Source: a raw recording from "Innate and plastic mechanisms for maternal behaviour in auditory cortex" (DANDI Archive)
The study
Mouse pups away from the nest emit ultrasonic distress calls, and virgin females can learn to retrieve them while co-housed with a mother and litter. The authors imaged excitatory or inhibitory neurons in the auditory cortex of females during pure tones, pup calls and tempo-morphed calls, to ask how much of the cortex's sensitivity to calls is innate and how experience and oxytocin shape it.

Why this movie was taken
It is one of many recordings, not chosen for what it shows. Mouse NV37 (C57BL/6), a pup-naive virgin, was imaged in vivo at baseline, before co-housing, while calls with changed inter-syllable intervals were played; the session label suggests call 71b, listed as a prototype. Sound times are not stored. Two-photon imaging of a calcium indicator (type not recorded) in excitatory neurons; a cell brightens as calcium rises with firing. One grey panel, 3.9 frames per second, 58.62 s excerpt (raw frames 1094-1327 of 2020). Five-frame running mean (1.3 s) and slight smoothing blur fast events; fine flicker is photon noise. Fixed contrast; motion and bleaching uncorrected. Scale not recorded; orientation may be rotated or mirrored.

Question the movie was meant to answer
Do excitatory neurons in a pup-naive female change in brightness while tempo-morphed calls are played, and if so which cells, when and for how long?

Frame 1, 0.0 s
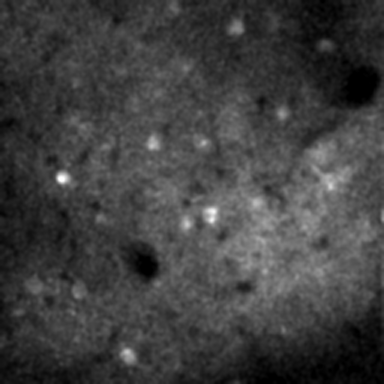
The excitatory neurons of this female's auditory cortex carry a calcium indicator, so each cell body reports its own firing: action potentials open voltage-gated calcium channels, calcium binds the indicator, and fluorescence rises, then fades over about a second or more as pumps and buffers clear the ion. Between the somata lies neuropil, a felt of dendrites and axons whose diffuse glow pools the activity of many cells. Auditory input from the thalamus and neighbouring cortex drives these neurons, while local inhibition usually keeps their responses sparse and brief. Pup calls are trains of syllables, and changing the gaps between them tests whether a female without pup experience already has cells sensitive to call rhythm.

At this moment about a dozen somata stand out, including a close pair near the middle of the tissue and one very bright isolated cell, while most neurons probably sit at low resting calcium and merge into the neuropil. One image cannot separate recent firing from strong indicator expression or an unhealthy, calcium-loaded cell; only a rise and decay will. The large unlabelled gaps are probably blood vessels crossing the plane, and the smaller ones capillaries or unlabelled cells. The brighter neuropil on one side may reflect denser expression or better optical access as much as activity.

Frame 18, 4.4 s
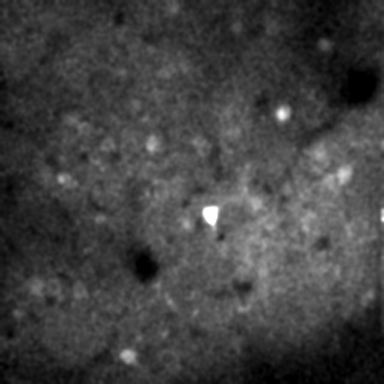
Calcium recovers in one set of neurons and then a different, partly overlapping set fires. Over the first two seconds the isolated cell loses over a third of its brightness, and both members of the central pair, the soma near the far edge and an otherwise steady soma beyond the pair dim with it. The focal plane holds, so these cells had probably fired shortly before the excerpt began, and their starting brightness was at least partly recent activity rather than strong expression alone.

Four separated cells then rise within about 1.5 s. A cell in the bright neuropil starts at about 1.8 s, and the soma beside the large vessel at 2.6 s, briefly clipping near 3.8 s before easing. The central-pair member nearer the dense neuropil climbs steeply from about 3.2 s and clips from 3.8 s, so its peak is unknown; a cell cut by the edge of the tissue beyond the neuropil peaks at about 4.4 s. A tapering extension below the central cell is probably a calcium-filled proximal dendrite. Its partner stays dim, so neighbours do not fire as a unit, and the neuropil does not surge. The clustering suggests shared drive, perhaps successive syllables, but without sound times spontaneous activity fits equally well.

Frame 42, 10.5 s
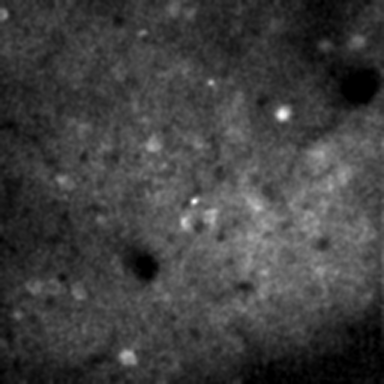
Firing passes from the central cell to other neurons. The central cell stays clipped until about 6 s, then falls steeply and by about 8 s is close to its neighbours, as expected when spiking stops and calcium is pumped out. Its dimmer interior now shows, probably because the indicator is largely excluded from the nucleus. The bright cell at the edge of the dense neuropil fades too.

As they decline, the soma beside the large vessel fires again. It had eased to about 6 s, then clips from about 6.5 to 9 s and recedes by 10.5 s. This second transient within a few seconds, starting before the first had cleared, shows a cell that bursts repeatedly; the isolated cell on the far side of the tissue stays dim. A narrow, slanted structure beside the central pair flares at 7.4-8.7 s and is gone by 10.5 s, probably a dendrite or a soma grazed by the plane.

By 10.5 s, tiny puncta and a soma near the large vessel have appeared while the rest of the tissue stays in focus, so the puncta are more likely active dendrites or axons cut in cross-section than refocused ones. These staggered, brief events fit sparse firing, but cannot be assigned to calls.

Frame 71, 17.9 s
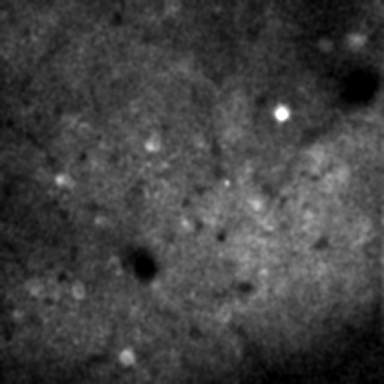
Firing returns to one central cell and then to the soma beside the large vessel, several seconds apart. The member of the central pair nearer the dense neuropil brightens to a peak at about 13.6 s, fades by 15.4 s and sinks nearly into the neuropil by 17.9 s, while its partner holds steady. This again argues that the neighbours are driven separately.

The vessel-side soma dims until about 16 s, though it never returns to its starting level, then rises from 16.4 s and clips from about 17.2 s. A rise this steep suggests a new volley of spikes, and this third bright episode shows a cell that bursts repeatedly, whether call-driven or spontaneous. Across the tissue, a small soma touching the isolated cell has its own weak transient near 15.4 s, and the isolated cell itself begins a slow climb from about 16 s. Its overlap with the vessel-side burst permits shared input, but one coincidence cannot show it.

The punctum above the pair dims, rebrightens at 14.3 s and vanishes by 16.6 s, when another appears elsewhere. The focal plane holds, so these are probably active neurites. The neuropil shows no matching surge, so any response remains sparse.

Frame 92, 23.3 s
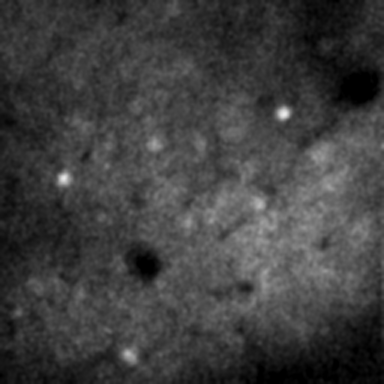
Firing passes from the vessel-side soma to the isolated cell across the tissue, the one that was brightest when the excerpt began. Its modest brightening at 17.9 s proves to be the foot of a much larger transient: it jumps at about 19.7 s, clips at 20.5-21.2 s and dims by 23.3 s. The vessel-side soma fades from its clipped level to a trough at about 21.8 s, as calcium clearance predicts, then regains a little. The two onsets are about 3 s apart, which weakens the idea of one shared drive, though different response latencies remain possible. The central somata and neuropil show no comparable rise, so activity stays sparse.

A punctum beside the central vessel appears at 20.5 s and is gone by 22.5 s, and two more flare near the ring-shaped cells at 21.5 s while the plane is still steady, so they are probably active neurites. From about 22.3 s a slanted capillary segment replaces small round gaps and those ring-shaped cells blur: the tissue has begun to move axially. Late dimming, and the vessel-side soma's small rebound, may not be purely physiological.

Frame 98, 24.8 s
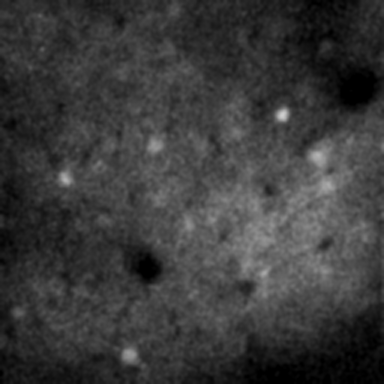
Axial movement of the cortex now outweighs any change in firing. Across the tissue, structures with no reason to act together fade at once: the margin soma, the soma at the near edge of the dense neuropil and the ring-shaped cells all dim by 24.8 s, while the slanted capillary segment shrinks to a small gap and another gap sharpens nearby. Unlabelled vessels cannot respond through the indicator, so the plane has left these cells.

Two neighbouring somata at the edge of the dense neuropil, toward the large vessel, do the opposite. The nearer one to the vessel rises from a faint patch after about 24.1 s and is distinct by 24.8 s, with a weaker rise in the cell just deeper. Shared input could recruit both, but a gain of only about an eighth, timed to the shift, fits their coming into the plane better.

The isolated cell dims steeply, continuing its calcium decay with some defocus, and the vessel-side soma fades slightly without a new burst. A short, thin structure beside a smaller vessel brightens at 23.8 s and softens by 24.8 s, probably a neurite briefly in focus. The neuropil does not surge.

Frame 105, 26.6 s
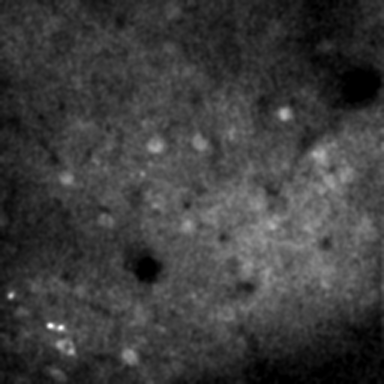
The imaged slice of cortex appears to change more than its firing does. Between 25.6 and 26.1 s a ring-shaped soma, a close pair of puncta beside it and a third punctum near the tissue edge all emerge, just as small capillary gaps sharpen and a thin process resolves in the dense neuropil. Unlabelled capillaries cannot respond through the indicator, so the tissue has probably moved axially. The puncta keep brightening through 26.6 s, but frame averaging would turn an abrupt shift into such a ramp, so added calcium in these neurites is possible but unproven. The soma's dark centre fits indicator excluded from its nucleus.

Of the two somata lying between the isolated cell and the large vessel, the fainter one emerges by 26.4 s while the steadier one changes little; refocusing and a small burst fit about equally. The isolated cell has settled at a low level, its decay complete or masked by defocus. The somata at the neuropil's edge nearest the large vessel fade into a cluster of softer ones, which strengthens the focal explanation for their earlier gain.

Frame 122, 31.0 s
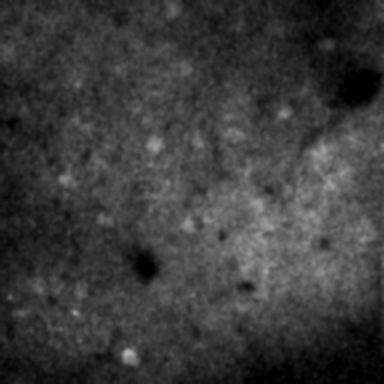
The clearest somatic candidate for renewed firing is the soma beyond the fading ring-shaped cell, near the tissue margin. It brightens from about 28.2 s, is brightest at 29.4-30.2 s and dims slightly by 31.0 s, a time course that fits a short spike burst followed by calcium clearance. The peak is only about 15 per cent above this cell's usual level, however, and its surroundings are returning to focus, so refocusing could explain much of it.

The paired puncta and the one at the tissue edge keep rising to a peak near 27.4 s, then decline smoothly over about 3 s and almost vanish by 31.0 s; the neighbouring ring-shaped soma peaks slightly earlier and fades alongside them. So gradual a shared fall is what calcium clearance in one active neuron and its neurites would give, but several pale somata and new small gaps emerge nearby at 28.7-29.4 s, so further axial movement remains a rival.

The fainter of the two somata between the isolated cell and the large vessel drops back by 28 s while its neighbour persists, so refocusing both together cannot fully explain it. The vessel-side soma continues a slow decline. Without a broad neuropil surge or sound times, no change can be assigned to a call.

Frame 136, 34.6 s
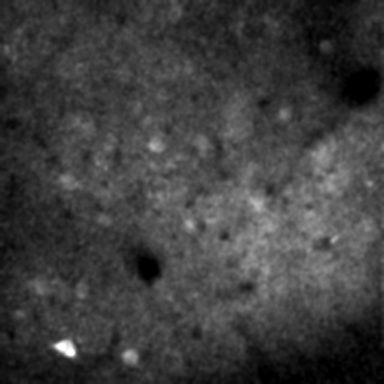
The neuron last seen as a ring-shaped soma at 26-28 s fires the clearest burst since the isolated cell's transient near 21 s. Indistinguishable from background at 31.5 s, it reappears as a ring at 31.7 s, is bright by 32.3 s, clips at 32.5-34.0 s and only begins to dim by 34.6 s. It occupies the same site, so its earlier appearance may have been a smaller burst and not only a change of focus. Its tapered outline suggests a pyramidal cell with calcium filling the bases of its dendrites. A darker centre is visible on the rise, as expected if the indicator is largely kept out of the nucleus. A small spot beside it brightens and fades faster, perhaps one of its dendrites, where a high surface-to-volume ratio clears calcium quickly.

Refocusing alone is unlikely, because the round soma next to it dims only slightly. That neighbour's near-steady level also shows that the burst was not shared locally, and the neuropil does not surge.

Elsewhere, pale somata blur and capillary gaps change, so a thin streak beside a capillary at 34.0 s may be a neurite coming into focus. One burst without sound times cannot be called a call response.

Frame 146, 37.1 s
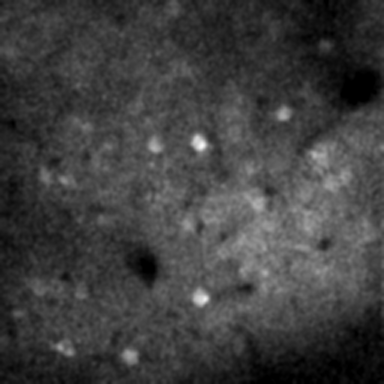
Three separated neurons fire in quick succession as the tapered neuron recovers. That cell falls from clipping through 36.3 s and by 37.1 s is a dim ring around a dark centre. This fits calcium clearance after its burst, while its round neighbour stays nearly steady.

A small soma touching the isolated cell leads: it rises from about 35.3 s, with a thin process at its tip, and peaks at 36.4 s, while the isolated cell itself stays low. The fainter of the two somata between the isolated cell and the large vessel then jumps at 36.6 s and is bright by 37.1 s. A soma beside the slanted capillary, beyond the central vessel, goes from undetectable to faint to bright over the same steps.

The last two start within one averaging window of each other, so common input, perhaps a call, is possible, but chance overlap is too, and averaging blurs which led. The steady soma beside the first of them does not join in and the neuropil does not surge, so recruitment remains sparse.

The vessel-side soma strengthens more gradually from about 35.8 s. Capillary gaps also sharpen, so refocusing may explain that gain, but it is less likely to explain the steep rises.

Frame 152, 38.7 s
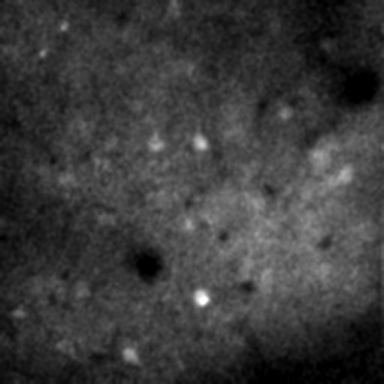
The two neurons that began firing together now part ways. The one lying between the isolated cell and the large vessel peaks at about 37.4-37.6 s and fades by 38.7 s, as expected once spiking stops. The steady soma beside it barely changes, so defocus alone is unlikely. The soma by the slanted capillary climbs on, clips from about 37.6 to 38.4 s and is only slightly smaller at 38.7 s. Common input could still have started both, but the second cell probably fired longer or more strongly; higher indicator levels could also prolong its clipping.

The tissue is moving axially again: from about 37.9 s the slanted capillary shortens, another gap sharpens and thin processes, probably dendrites, emerge from the first neuron and its steady neighbour. Two far puncta appear with this shift, so they need not be active neurites. The tapered neuron's ring nearly disappears, through calcium clearance, defocus or both. The vessel-side soma, which rose modestly to about 37 s, also dims, so a small burst and refocusing remain alternatives for that gain. The neuropil shows no surge.

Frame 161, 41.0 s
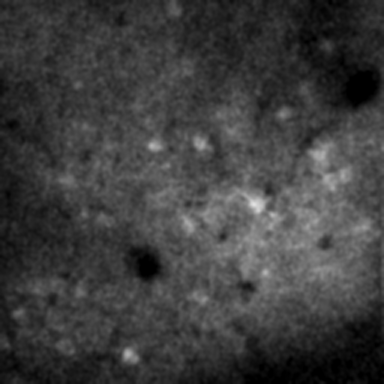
Firing passes from the soma beside the slanted capillary to a neuron at the near edge of the dense neuropil. The capillary-side soma drops from clipping at 38.7 s to a faint ring by about 40 s and almost merges into the neuropil by 41.0 s. This fall fits calcium clearance after spiking stops; the adjacent capillary gap and the soma near the tissue margin persist, so defocus alone is unlikely.

The neuropil-edge cell is only a pale patch at 39.9-40.4 s, then brightens sharply by 41.0 s together with a thin process curving away from it. Calcium entering both soma and dendrite during a spike burst would light them together. The plane is returning toward focus at the same time, but the rise is far larger than that of nearby cells and the small gap beside it stays in view, favouring firing. The local brightening does not become a general neuropil surge.

The two somata between the isolated cell and the large vessel lose their visible processes, and the far puncta vanish by 39.4 s, probably through further axial movement. That may also explain the extra soma resolving near the large vessel.

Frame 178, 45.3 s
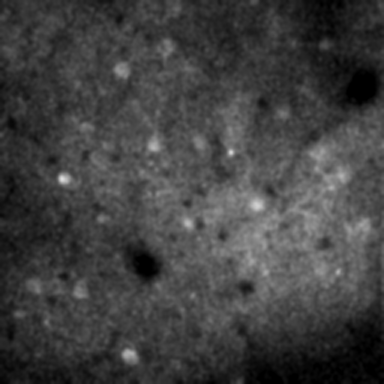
The neuron at the edge of the dense neuropil completes its burst as the isolated cell, silent since about 25 s, fires again. The neuropil cell clips at about 41.7 s with several dendrites lit, consistent with spikes backpropagating from the soma and opening dendritic calcium channels. Most dendrites fade by 43.0 s, while the soma dims more slowly to a soft round spot by 45.3 s, probably because thin processes clear calcium faster. The adjacent capillary gap persists, so defocus alone does not explain the fall.

The isolated cell is barely visible at 41.7 s, bright by 42.5 s, clips at 43.0-43.8 s and is dimmer by 45.3 s. A soma deep in the neuropil toward its outer edge brightens from 41.2 s and peaks at 42.2 s with a thin process, and a profile at the tissue margin peaks near 42.8 s. Four structures active within about 2 s suggest shared drive, but do not prove it, and the neuropil does not surge.

At 44.5-45.3 s two pale somata beyond the isolated cell and a punctum emerge. The plane has steadied again, so new firing is more likely than refocusing.

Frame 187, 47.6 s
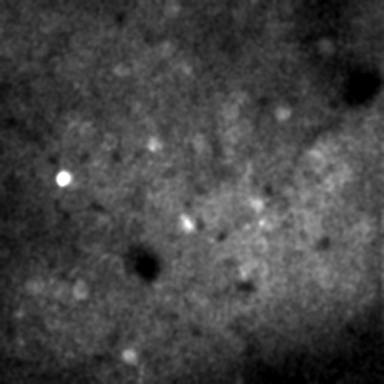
Firing returns to the isolated cell and then reaches one member of the original central pair. The isolated cell is modestly bright through 45.8 s, climbs at 46.1 s and stays clipped from 46.6 to 47.6 s. This fits a new volley of spikes adding calcium before the last load had cleared. The central-pair member farther from the dense neuropil barely changes until 47.1 s, then brightens sharply by 47.6 s into an elongated shape, perhaps soma plus proximal dendrite. Its adjacent capillary gap persists, so firing is more likely than refocusing. The other member of that pair, which had burst alone near 4 s, does not join in, so these neighbours again fire separately.

The two onsets are about a second apart: successive syllables or independent bursts could both produce this. The general neuropil does not surge.

The two pale somata peak about half a second apart, at 45.6 and 46.1 s, the second with a short process, and both decay by 47.6 s along with the punctum between the large vessel and the neuropil. Staggered rises and falls in an otherwise steady plane fit brief somatic bursts and calcium clearance better than axial movement.

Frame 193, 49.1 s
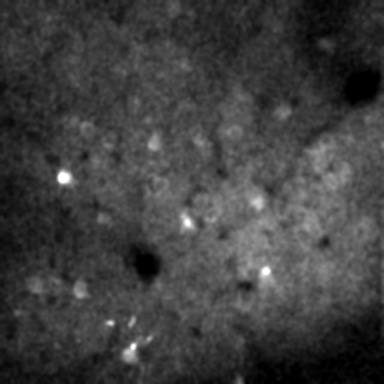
A cluster of fine processes beside the soma near the tissue margin gains calcium as the elongated central neuron completes its burst. That neuron clips from about 47.9 to 48.6 s and is dimmer by 49.1 s, as expected when spiking stops and calcium is cleared. The isolated cell is still clipped, but its saturated core has already shrunk by more than a third, so it too is recovering.

From 48.0 s, several short segments emerge together and strengthen through 49.1 s, while the soma they border changes little. They may be branches of one active neuron cut by the plane, lit by spikes spreading into dendrites or by local dendritic input. In the dense neuropil a compact spot flashes at 48.1 s and fades, while a second, beside a small vessel, rises from 48.1 s and is clipped by 49.1 s, as bright as a bursting soma; it may be a small soma or a thick neurite.

The field as a whole stays in the same plane, so calcium entry explains these processes better than refocusing, although a small local shift cannot be excluded. The neuropil shows no general surge.

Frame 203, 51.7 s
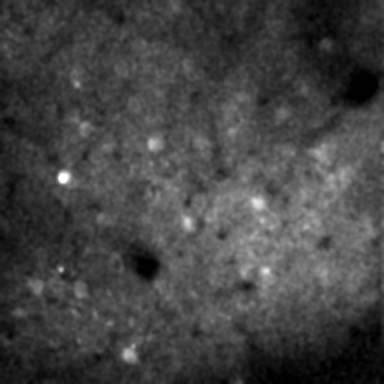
The fine processes beside the margin soma lose their signal together, mostly between 50.2 and 51.5 s, and are nearly gone by 51.7 s. Their shared rise and fall over about 3 s, with the tissue otherwise in steady focus, fits one neuron's dendrites clearing calcium after a burst. The soma they border stays visible but loses the bright spot on its edge, so that spot was probably one of these processes.

The isolated cell's saturated core shrinks until about 50 s and then grows slightly again, suggesting that partial clearance was met by some further spiking. The compact spot in the dense neuropil falls to an intermediate level and holds, and the elongated central neuron shrinks to a small oval, continuing its decline. The soma at the near edge of the dense neuropil becomes slightly brighter from 50.4 s, too modest to call a burst.

New puncta emerge elsewhere, one fading again by 51.7 s, probably active neurites since the plane holds. No general neuropil surge occurs, so recovery outweighs new recruitment here.

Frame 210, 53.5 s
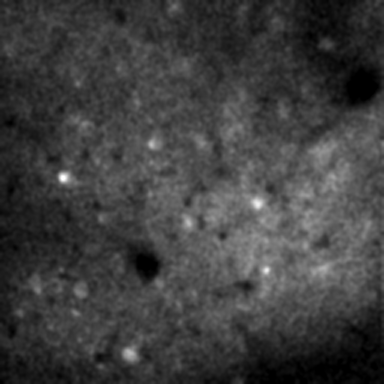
Calcium clearance outweighs new somatic firing, while fine processes in the outer dense neuropil gain signal. The isolated cell, still saturated at its centre, resumes the recovery that had stalled after 50 s and shrinks to a small bright core. The elongated central neuron also keeps dimming, mainly after 52.2 s; its neighbouring capillary gap persists, which favours calcium decay over defocus alone. The soma at the near edge of the dense neuropil stays bright without a new burst, so sustained calcium or strong indicator expression could explain its signal.

Slanted, nearly parallel strands emerge by 52.3 s, remain through 53.2 s and soften slightly by 53.5 s. They are probably dendrites or axons. Their joint appearance could reflect calcium entry along one branching arbor, and this is the likelier reading because most of the field stays in focus; a small local shift, hinted at by a lengthening capillary gap, remains possible. A streak in the ring-shaped-cell region brightens and fades over the same period, another probable neurite. No general neuropil surge follows.

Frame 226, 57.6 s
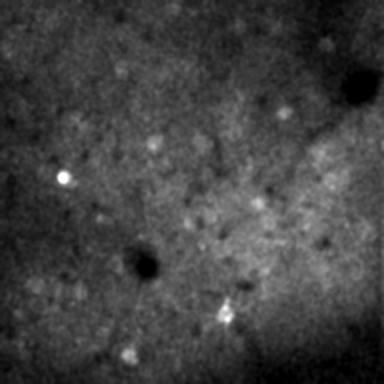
Firing returns to the isolated cell, then reaches a tapered neuron at the outer edge of the dense neuropil. The isolated cell, reduced to a small core at 53.5 s, clips broadly by 54.3 s, looks largest at 54.8-55.5 s and shrinks by 57.6 s. This fits a new volley of spikes before full recovery, followed by calcium clearance. A faint beaded strand extends from it at 54.3-54.8 s and then disappears, probably a dendrite that briefly gained calcium.

The tapered neuron is undetectable at 56.8 s but bright by 57.6 s, with a process at its tip and a darker centre, suggesting a pyramidal cell. The nearby capillary gap and margin soma persist, so firing is more likely than refocusing. The vessel-side soma, the cell that clipped three times in the first 21 s, begins to brighten within about half a second of it. Its rise is modest but it is a known responder and the plane is nearly steady, so a small burst is likely; shared input is possible, though one coincidence cannot show it.

The slanted strands disappear, and the soma at the near edge of the dense neuropil dims. Without a neuropil surge, activity remains sparse and unassignable to calls.

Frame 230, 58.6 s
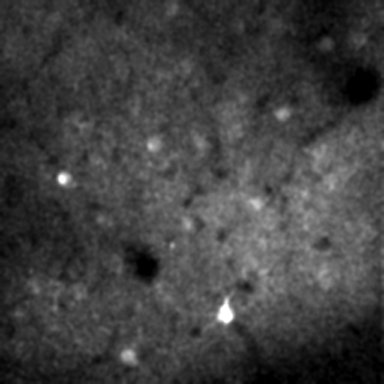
The tapered neuron at the outer edge of the dense neuropil continues its burst, and calcium now reaches its dendrites. The soma brightens until its darker centre is lost to clipping at about 58.1 s, and it is still clipped at 58.6 s, so its peak and recovery are not captured. The process at its tip, probably the apical dendrite, stays bright. Thin branches from the base are clearest at 57.9-58.1 s and fainter by 58.6 s, consistent with backpropagating spikes followed by faster clearance in thin dendrites, though slight defocus could also fade them.

The isolated cell keeps shrinking as its calcium clears. The vessel-side soma rises alongside the tapered neuron to a modest peak at about 58.1 s and has begun to dim by 58.6 s. Its onset keeps shared input possible, but the two bursts differ greatly in size. One punctum beside the central vessel replaces another, and a pale soma emerges beyond the large vessel; the plane drifts slightly here, so refocusing may contribute to these small changes.

The excerpt ends with firing still sparse and staggered: these cells are active, but call sensitivity cannot be judged without sound times.

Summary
Spikes open calcium channels in the excitatory neurons, the indicator brightens, and clearance dims it over seconds. Thalamic and cortical input drives the cells; inhibition usually keeps responses sparse. Firing here is sparse and staggered, and two cells dominate. The isolated cell is bright at the start and bursts near 20-21 s, 43-44 s, 46-50 s and 54-56 s, staying saturated at its core from 46 s almost to the end. The soma beside the large vessel clips near 3.8 s, 6.5-9 s and 17-20 s, then decays over about 10 s. Shorter bursts occur in one central-pair neuron (4-6 s), a tapered neuron beside the margin soma (32.5-34 s, after a fainter appearance at 26-28 s), a soma between the isolated cell and the large vessel (37.5 s), a capillary-side soma (37.6-38.4 s), a neuropil-edge cell (41-42 s), the other central-pair neuron (47.9-48.6 s) and a second tapered neuron (58 s to the end). The neuropil never surges. The focal plane is nearly steady before 22 s and after about 42 s, but shifts between, with low points near 25 and 39 s, so small changes in that middle stretch are ambiguous.

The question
Partly. Excitatory neurons in this pup-naive female do change in brightness: about fifteen somata show clear transients. Most single bursts stay above half height for about 2-5 s; the two repeat bursters stay bright for 9-12 s at a time. Some starts cluster: four cells rise between 1.8 and 3.3 s, three between 35.3 and 36.6 s, and several structures around 41-43 s, which would suit common input. Most of the largest transients fall when the plane is steady, and those inside the moving stretch far exceed the change in their neighbours, so they are not focal shifts. Whether calls caused them is not answered: sound times are missing, spontaneous firing looks identical, and averaging blurs onsets. Clipping hides peaks and lengthens apparent durations.

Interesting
1. Two cells fire repeatedly while most responders burst once or twice. Both are also among the brightest, most changeable cells in another baseline recording of the same field, so this is a property of the cells or their inputs, not of one moment. In awake rat auditory cortex most neurons are silent most of the time and small, changing subsets are highly active (PMC2214813). Repetition is certain; strong drive, intrinsic bursting or a high calcium load could cause it. Test: compare silence with calls, then record the cells by targeted patch clamp.

2. Calcium appears in dendrites along with somatic bursts. Processes light with the neuropil-edge cell (41-42 s) and the last tapered neuron (57.6-58.6 s), and thin branches fade first. This suggests backpropagating spikes with faster clearance in thin processes. Confidence is moderate, because defocus also fades branches. Test: fast volumetric imaging of sparsely labelled cells.

3. The tissue makes an axial excursion of about 20 s. At its low point near 25 s the ring-shaped somata, the margin soma and the neuropil-edge cell fade together, then return. In awake mice axial shifts of several microns accompany movement and can mimic activity, especially in structures as small as boutons (PMC7318612), and movement also lowers sound-evoked firing in auditory cortex (PMC6751373). The excursion is well supported; a link to this female's behaviour is a guess. Test: film the animal and image a calcium-insensitive reference fluorophore.

